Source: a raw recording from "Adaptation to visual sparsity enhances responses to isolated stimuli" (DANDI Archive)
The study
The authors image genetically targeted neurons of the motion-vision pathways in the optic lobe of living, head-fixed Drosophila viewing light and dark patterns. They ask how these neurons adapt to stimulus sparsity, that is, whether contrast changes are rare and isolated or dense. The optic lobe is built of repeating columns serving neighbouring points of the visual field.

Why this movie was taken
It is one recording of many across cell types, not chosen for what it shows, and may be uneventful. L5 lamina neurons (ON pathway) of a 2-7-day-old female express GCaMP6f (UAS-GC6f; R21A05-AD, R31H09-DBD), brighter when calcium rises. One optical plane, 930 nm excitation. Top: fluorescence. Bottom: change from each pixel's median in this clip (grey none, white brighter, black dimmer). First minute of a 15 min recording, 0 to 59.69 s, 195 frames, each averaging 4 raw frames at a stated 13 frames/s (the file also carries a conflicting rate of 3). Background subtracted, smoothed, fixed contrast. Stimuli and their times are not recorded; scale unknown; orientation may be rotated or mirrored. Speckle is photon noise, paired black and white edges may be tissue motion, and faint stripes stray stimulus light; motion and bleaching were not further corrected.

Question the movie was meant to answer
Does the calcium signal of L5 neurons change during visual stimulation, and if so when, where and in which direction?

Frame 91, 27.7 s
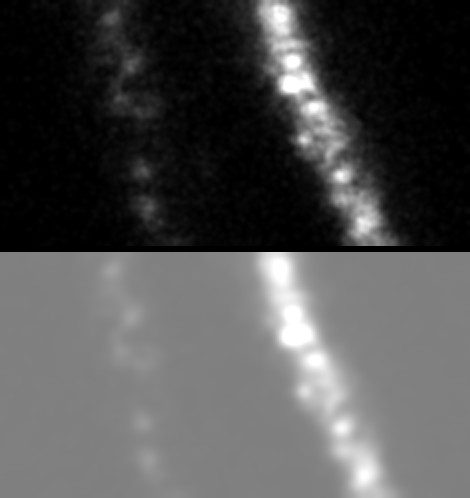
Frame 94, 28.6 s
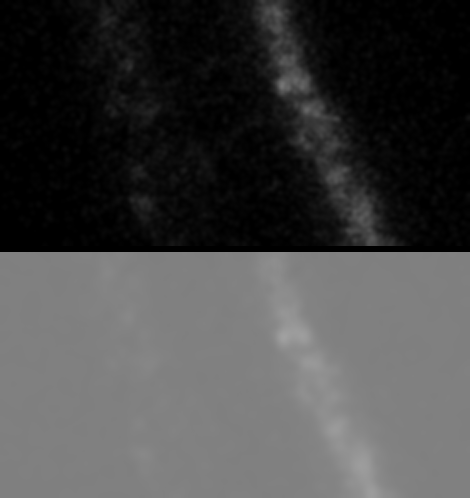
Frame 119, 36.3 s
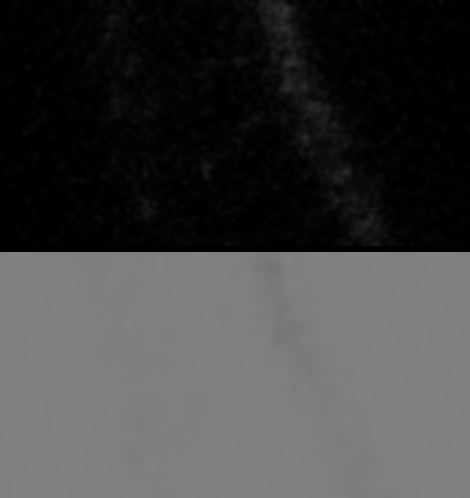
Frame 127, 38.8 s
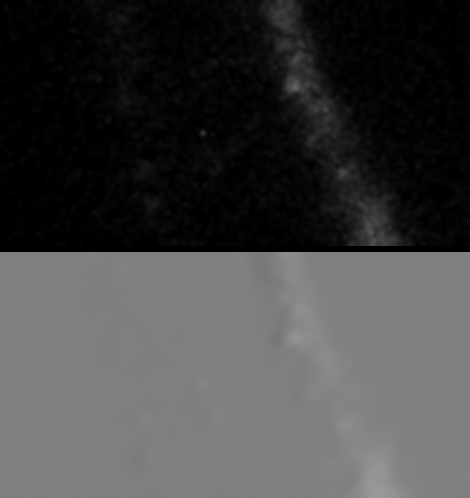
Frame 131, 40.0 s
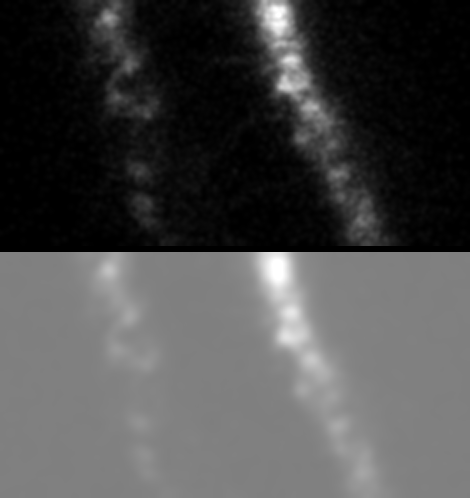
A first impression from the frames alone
Same-direction sweeps do not share one layer order, so there may be more than two stimulus directions. Seen: at 27.1 s the upper half of the fainter layer is bright while the main layer is only weakly raised at its upper end. At 56.0 s the main layer is already bright from that end to the central cluster, while the fainter layer is bright mainly at its first beads. This qualifies the summary's claim that the fainter layer leads in both. Likewise at 39.1 s the fainter layer is dark while the lower main layer is bright, but at 46.8 s its lowest beads are already raised. A fixed retinotopic offset with one repeated edge per direction predicts the same order each time. Inference: the edges may differ in orientation or speed (for example diagonals), so the one-dimensional cut shows only a projection of the motion. Sampling at about 0.3 s shifts phase but should not change how far one layer is ahead when the other is at a matched stage.

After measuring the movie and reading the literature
Four sweeps suggest edges along two axes
In a fly's L5 visual neurons, two waves of activity that seem to travel the same way keep the same order between two layers of nerve endings, but the lead of one layer is about half as long in one wave, as expected if edges crossed the fly's view along two different axes.

L5 terminals in the fly medulla form a map, so an edge crossing the visual field lights beads in sequence. This plane cuts a bright and a faint L5 arbor layer, and four sweeps cross them at 27, 39, 47 and 56 s. The first reader saw different layer orders in sweeps running the same way and suspected more than two stimulus directions.

The literal claim fails. At matched height the faint layer leads in 6 of 6 beads at both 27 and 56 s, and follows in 6 of 6 at both 39 and 47 s. The lower-bead cue at 46.8 s compared unmatched stages: the main layer had already peaked there while the faint beads were just starting.

The size of the lead does differ. It is smaller at 56 than at 27 s in 6 of 6 faint beads, about 0.07-0.20 s against 0.25-0.37 s, and smaller at 47 than at 39 s in 5 or 6 of 6, depending on the measure. Identical simulated edges with random sampling phase rarely differ so much, except that the lower-layer 39/47 s difference is not significant. During seven field-wide flashes beads scatter by only 0.02-0.05 s, so no layer is inherently late.

A single axis at any speed predicts one spatial component. The 17 beads by 4 sweeps need two: 0.41-0.48 against at most 0.27 in simulations that include frame averaging. This survives doubled noise and removal of beads with early rises. It does not survive tripled noise, it is only 6-9% of the variance, and the faint layer alone shows no second component. The evidence thus rests on the main layer and the comparison between layers.

The best grouping is 27 opposite 39 and 47 opposite 56, in all bead resamplings. The first pair is nearly an exact reversal, the second is not. The main fronts also follow a weak early rise after about 1.9, 1.5, 0.45 and 2.5 s, so look-alike sweeps did not share one start-to-arrival delay. That the rise marks edge appearance is inferred.

More than one axis is likely (0.85); four directions is the leading version (0.65). The cause is untested: there is no stimulus log, each direction occurs once, and none of five other clips has comparable sweeps. Edges in four directions are a standard probe in such work (PMC13211874), so the explanation is ordinary. The source paper's Methods could not be found.

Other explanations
1. One axis, same edge, difference from 4-frame averaging or noise (about 7%). For: not excluded if onset noise is three times flash scatter. Against: simulation of the same averaging and sampling phase reaches at most 0.27 against 0.41-0.48; survives doubled layer-specific noise.
2. One axis with different speeds (about 3%). For: lag sizes differ across sweeps, C largest. Against: speed rescales all lags together and adds no second component; main-layer M1-M10 spread is alike in 27 and 56 s (-0.29/-0.35 against -0.36/-0.37 s) but the layer lag halves.
3. One axis with the early main-layer rise, adaptation or response shape shifting main-layer onsets (about 5%). For: the rise is mainly in the main layer and differs between sweeps; the faint layer alone shows no second component. Against: the fit allows a changing baseline; the effect survives dropping M1 and M8-M11.
4. Tissue motion or focus (about 2%). Against: small x shift at sweep peaks and wide ROIs agree; a z shift was not measurable.
5. Layer-specific fixed delay (under 2%). Against: flash latencies of all 17 beads lie within about 0.08 s and the lag reverses with direction.
6. Two axes that are not two opposite pairs, e.g. unrelated obliques (about 20%, inside the more-than-one-axis reading). For: 47 and 56 s are not exact reversals.

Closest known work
Nearest: PMC13211874 (opened at matched passages). Full-contrast bright and dark edges in four directions select T4/T5 terminals, eight directions test C2/C3; lamina cells report retinotopically to the medulla. Same: multi-direction edge probe, columnar cells in medulla layers. Differs: not L5, no comparison of layer order between sweeps in the passages read. What is left as new is only the reading of edge axis from the lag between two L5 arbor layers.
PMC10522332 (opened at matched passages): three screens spanning 270 deg; T4/T5 ROIs classed by light versus dark edges. Differs: no L5 layer timing in passages read.
PMC8371135 (opened at matched passages): Tm receptive fields from horizontal or vertical bars and noise. Differs: no sweeps or L5 layer lag.
PMC8658541 (abstract only): tomographic receptive-field mapping; related principle only.

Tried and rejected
Snapshots at unmatched stages (wrong sign at the lowest beads for 39 vs 47 s). Change of layer order (0 of 6 beads at matched height). Tissue motion. Fixed bead latency. Dependence on a single bead (jackknife 0.37-0.48). Sampling phase and identical-edge nulls. Equal noise in both layers: faint beads are noisier, so the null was rerun by layer. Faint layer alone: negative. Saturation: up to about 860 display pixels near peaks, not corrected. Averaging of 4 raw frames was simulated; raw frames were not available.

